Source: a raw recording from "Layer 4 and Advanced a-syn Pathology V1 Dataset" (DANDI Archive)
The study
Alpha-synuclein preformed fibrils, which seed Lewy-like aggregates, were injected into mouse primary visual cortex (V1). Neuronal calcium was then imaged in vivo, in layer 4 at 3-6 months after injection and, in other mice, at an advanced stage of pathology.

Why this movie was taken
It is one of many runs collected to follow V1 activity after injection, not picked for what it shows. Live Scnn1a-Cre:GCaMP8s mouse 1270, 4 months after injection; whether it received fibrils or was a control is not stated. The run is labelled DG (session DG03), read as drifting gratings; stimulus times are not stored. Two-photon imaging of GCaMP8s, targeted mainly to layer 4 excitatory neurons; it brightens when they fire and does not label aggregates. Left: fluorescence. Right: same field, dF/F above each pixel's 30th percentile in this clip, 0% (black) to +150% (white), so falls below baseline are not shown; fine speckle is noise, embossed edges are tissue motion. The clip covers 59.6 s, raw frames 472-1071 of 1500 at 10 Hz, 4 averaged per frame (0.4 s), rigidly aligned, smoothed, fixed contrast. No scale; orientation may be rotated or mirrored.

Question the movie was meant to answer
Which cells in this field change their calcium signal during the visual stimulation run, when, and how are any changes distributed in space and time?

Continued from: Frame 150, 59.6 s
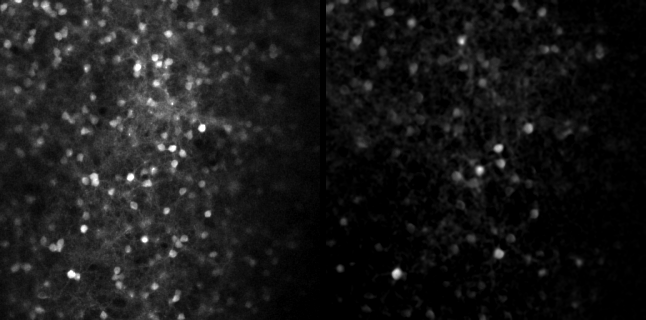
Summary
The labelled cells, probably mostly layer 4 excitatory neurons, turn thalamic and recurrent input into spikes. Calcium enters with each spike and GCaMP8s brightens, so its signal follows firing with some lag. Over the minute, a small, changing set of neurons was active among many quiet neighbours. The bright pair left of centre fired strongly at about 13-17 s and again, nearly in step, at 19.2-20.0 s; only its right cell surged near 25 s, and a third neuron touching that cell fired from 30 s, peaking at 32.8 s. Two lower-half neurons burst together at 22.4 s, upper-half cells dominated at 30-34 s, and a left cluster fired at 36.8 and 45.2 s. A lower-left group burst at 40.0 s, and scattered upper-half neurons came on together at 46.4 s. A group right of centre was active from 50.8 s, with neurons there still raised at 59.6 s. Neuropil brightened in brief episodes, notably at 10-13, 18-19, 30, 50.8 and 52-53 s, and dropped abruptly across the field at 34.4, 38.4 and 54.4 s without lateral movement. Diffuse signal also rose about every 4 s. Many somatic events lasted seconds, probably through continued spiking.

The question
Partly answered. Which cells changed, and when, is clear for the compact somatic events: the bright pair (14.4-20.0 s), the lower-left neuron (40.0-45.2 s), scattered upper-half somata (46.4-49 s) and the group right of centre (50.8-59.6 s). Active cells were intermixed with quiet ones, with occasional local groups and no travelling front. Part of the diffuse signal is probably driven by the gratings: it rises and falls by about 8% on average with a period near 4 s, about a fifth of its faster variation. Alone, this clip is only suggestive, but the same period appears in four other grating runs, clearly in two other mice, and not in one spontaneous run. Stimulus times are missing, so this remains an inference, and onsets of single-cell events were not convincingly tied to the rhythm. The baseline method can also hide steadily active cells. The movie cannot show an effect of fibrils, since treatment is unknown and aggregates are unlabelled.

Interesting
1. Close neighbours were only loosely coupled. The bright pair ignited separately at 14 s, nearly together at 19.2 s, and apart at 25 s, and the third touching neuron fired later, alone at its peak. They may share some input but differ in tuning or threshold. The separate events are fairly certain, the cause is not. Test: pairwise correlations over many grating trials, then paired recordings or single-cell optogenetic stimulation.

2. The neuropil kept a rhythm of about 4 s that single somata did not clearly share. In layer 2/3, neuropil responds to gratings more reliably than neighbouring cells (PMC5519560), as expected if it pools many inputs. Some episodes accompanied brain movement (18.4, 30.8 s), but over the clip diffuse signal did not track lateral displacement. Confidence in the rhythm is moderate, in its visual origin moderate to low. Test: align to stimulus times, record running and pupil size, and add a calcium-insensitive red marker to correct motion and focus.

3. Fine processes, probably dendrites, often dimmed before their somata (20.0-21.2 and 40.0-41.2 s). Faster dendritic clearance or fading dendritic input could explain this, but so could focus loss. Confidence is low. Test: fast volumetric imaging of sparsely labelled neurons, comparing fibril-injected and control mice.

